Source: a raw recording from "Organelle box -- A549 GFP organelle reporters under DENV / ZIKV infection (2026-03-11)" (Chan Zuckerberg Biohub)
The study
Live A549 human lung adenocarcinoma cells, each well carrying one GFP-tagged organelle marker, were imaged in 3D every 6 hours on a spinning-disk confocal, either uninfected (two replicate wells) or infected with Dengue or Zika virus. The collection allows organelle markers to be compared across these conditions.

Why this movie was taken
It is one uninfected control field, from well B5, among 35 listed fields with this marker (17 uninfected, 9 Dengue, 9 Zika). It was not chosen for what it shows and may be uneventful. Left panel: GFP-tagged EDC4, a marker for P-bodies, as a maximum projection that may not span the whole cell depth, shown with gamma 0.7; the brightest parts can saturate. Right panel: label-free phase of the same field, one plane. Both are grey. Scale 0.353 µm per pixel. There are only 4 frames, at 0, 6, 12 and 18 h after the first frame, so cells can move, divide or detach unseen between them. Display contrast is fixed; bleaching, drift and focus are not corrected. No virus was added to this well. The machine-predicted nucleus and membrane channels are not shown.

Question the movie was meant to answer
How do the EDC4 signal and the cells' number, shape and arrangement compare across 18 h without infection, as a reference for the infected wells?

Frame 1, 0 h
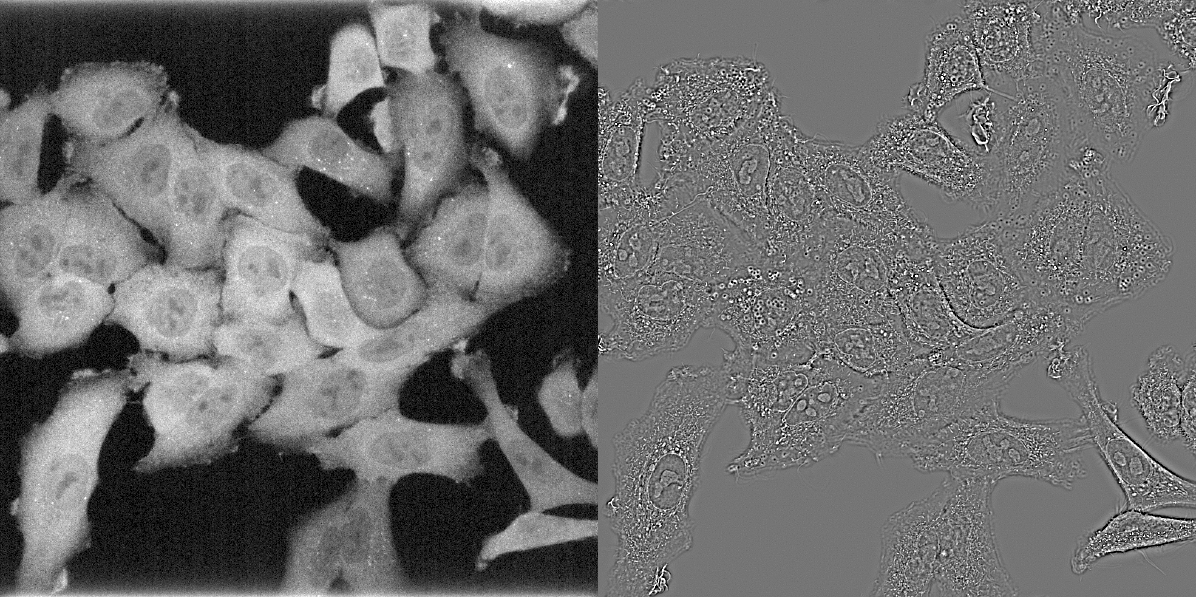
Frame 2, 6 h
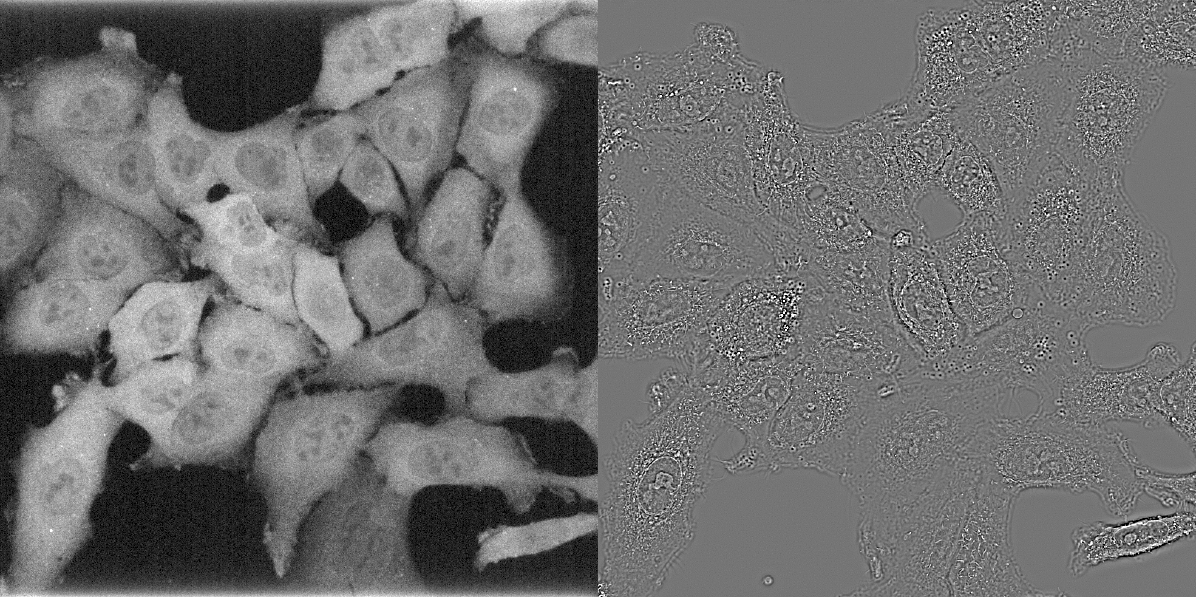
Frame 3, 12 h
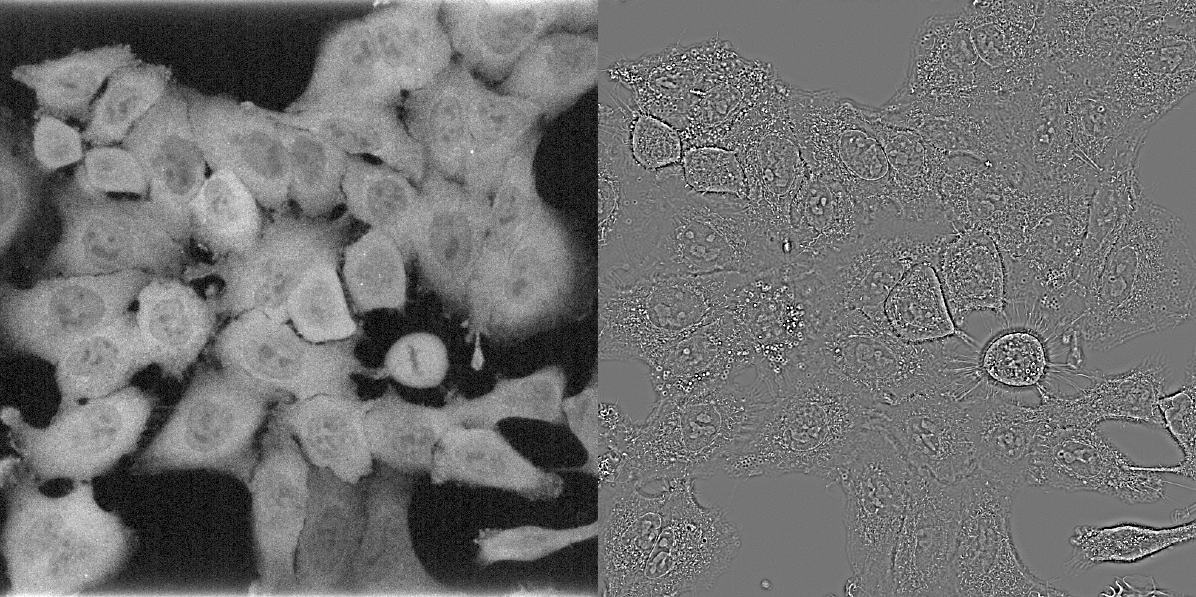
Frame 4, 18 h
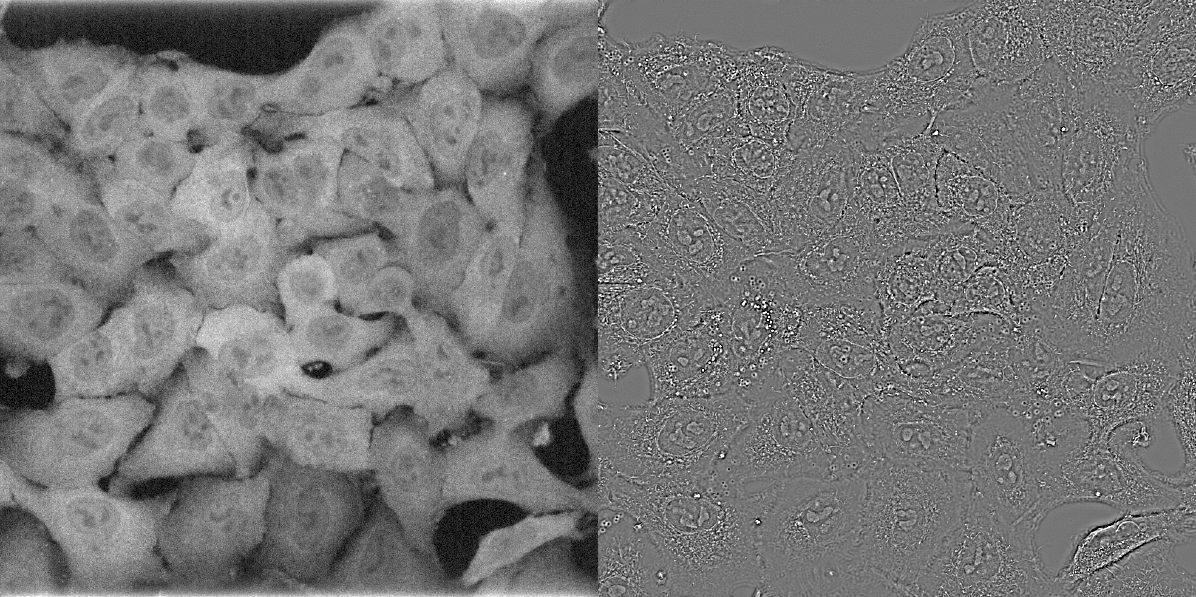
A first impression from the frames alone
Detectable EDC4 puncta drop early in uninfected cells and do not recover. Frames: several cells hold small puncta at 0 h, few do at 6 h, and the later counts in the notes (53, then 20, 13 and 5) reach the noise level. The diffuse signal falls only about a tenth. Three other uninfected fields fall in the same direction, so this is probably not peculiar to one field. Knowledge: P-bodies respond to translation, stress and the cell cycle. Inference: puncta at 0 h may be left over from handling, medium change or low density and dissolve as the cells settle. Selective bleaching or a shift in sampled depth remains possible. Either way, puncta loss cannot be read as viral without time-matched controls.

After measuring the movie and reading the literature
Faint EDC4-channel dots drop early, virus or not
In all six fields of A549 cells examined (four uninfected, one Zika, one Dengue), small bright dots in the channel for the P-body protein EDC4 became about 1.7 to 2.5 times sparser in ordinary cells within six hours, but the counts are small, one of two counting rules does not show it in the main field, and the cause is untested.

What could not be tested comes first: whether light exposure causes the drop (no once-imaged well), whether the spots are P-bodies (no second marker or untagged control), whether single cells lose them (no tracking, no per-cell count), and whether they left the sampled depth (no stacks).

EDC4 is a P-body scaffold, but in these A549 cells the GFP signal is mostly diffuse with occasional faint spots. In the main field, spots above noise number 21, 11, 7 and 5 at 0, 6, 12 and 18 h. This is weak alone: fixed-contrast counts go 6, 9, 3, 4, dark minima equal or outnumber spots after 0 h, and some hits are edges. Over six fields the fall is clearer. Ordinary cells hold 200, 132, 112 and 124 spots in total (sums of), falling by 6 h in 6 of 6 fields: four uninfected, one Zika, one Dengue. By fixed contrast the total falls in 4 of 6. Two fields show it only after hand masking of puncta-rich cells. "Do not recover" is too strong, since 3 of 6 rise again by 18 h.

Injected spots were found as well later as at 0 h in main, and texture is steady. Diffuse bleaching predicts less loss than seen in 3 of 4 evaluable fields, but it suffices in the Zika field, and a doubled bleaching nearly fits main. Two groups of cells with dim cytoplasm and bright puncta, one uninfected and one in the Dengue field, keep peak and sharpness where measurable, although their peaks reach the display ceiling.

The data form matters. Maximum projection, size reduction and eight-bit display hide faint spots, may miss slices, and let flattening or thickening cells change spot contrast. They could have produced part of the fall; stable texture argues against focus, not against this.

Identity is open. Spots in ordinary cells coincide on average with phase-dense granules; those in the rich cells do not. Only about a third are on such granules, the main field alone does not show it significantly, and the share does not fall with time. A mixture of P-bodies and vesicles is an inference.

The nearest opened paper, PMC8547432, reports more EDC4 puncta at low density in endothelial cells. The islands here fill in, so density is plausible, but neither it nor handling was tested.

What stands: in these six fields an early drop in EDC4 spots occurs without virus too, so it cannot by itself be read as viral. That is a useful caution and modest biology.

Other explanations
1. Spot-selective bleaching (about 25% as main cause). For: main nearly fits twice-diffuse loss. Against: other2 falls further than that (40, 31, 31 predicted; 23, 20, 12 seen); rebound in 3 of 6. Dcp1a in P-bodies refills in seconds (PMC3534667); EDC4 not tested. Never-illuminated wells are missing.
2. Spots are partly autofluorescent or GFP-containing vesicles, not P-bodies (about 35% that this is an important part; it concerns identity and can combine with 1 or the biology). For: spots in ordinary cells lie on phase-dense granules (0.53 +/- 0.09 SD at 0 h, n = 220; 0.56 +/- 0.06 later, n = 492; neighbours about 0), those in rich cells do not (0.09 +/- 0.06, n = 365, from two cell groups). Against: not established in main alone (0.38 +/- 0.22, n = 44); only about a third lie on dense granules, against about 0.17 by chance; that share does not fall (0.31, 0.25, 0.38, 0.34); weak for the brightest (0.25 +/- 0.12). Spots recur between frames, so errors are too small, and the automatic mask left some rich-cell spots in the ordinary class.
3. Sampled depth, focus or projection (about 15%). Texture and bright-spot sharpness are stable, but out-of-range z slices cannot be excluded.
4. Dilution by spreading: inflates the density falls; totals fall less (24-48% at 6 h).
5. Noise and edges: matter in main; not in other2 or other4 at 0 h (42 bright to 8 dark, 41 to 10).
6. Mitotic P-body loss: few mitotic cells are seen, so unlikely.

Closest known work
Nearest opened: PMC8547432 (passages): HUVECs seeded at low density had more EDC4 puncta per cell than at medium or high density. Same: fewer EDC4 puncta with more crowding. Differs: fixed endothelial cells, endogenous EDC4, seeded densities, per-cell counts. Left as new: only a live early decline in GFP-EDC4 A549 fields, shared by uninfected and virus-exposed wells, and the phase-dense coincidence.
PMC3534667 (passages): live GFP-Dcp1a over 14-15 h; P-bodies rise from about 4 to 7 in S/G2 and vanish in mitosis. No population-wide decline in the passages read.
PMC9987799 (passages): EDC4 interactions and P-body integrity; no time effect in the passages read.
PMC13615683 (passages): DYRK1B activity maintains P-body number; different perturbation.
Emara and Brinton 2007 (PMC1885624): could not be opened; title seen in a reference list, on West Nile/dengue interfering with P-body assembly.

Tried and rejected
Simple difference-of-Gaussians counts were dominated by edges and clefts and replaced. The uncleaned detector gave more dark minima than bright spots in main at all times (30/35, 16/46, 7/38, 5/51). The automatic rich-cell mask missed parts and failed at 18 h in other6, making ordinary totals look flat in other3 (54, 45, 55, 52) and other6 (40, 49, 44, 80); hand boxes for rich cells and debris, drawn after seeing this, gave the falls reported, so those two fields depend on the masking. Loss of sensitivity in main: rejected by injection. Defocus: not supported. Selective loss of phase-dense spots: not supported.

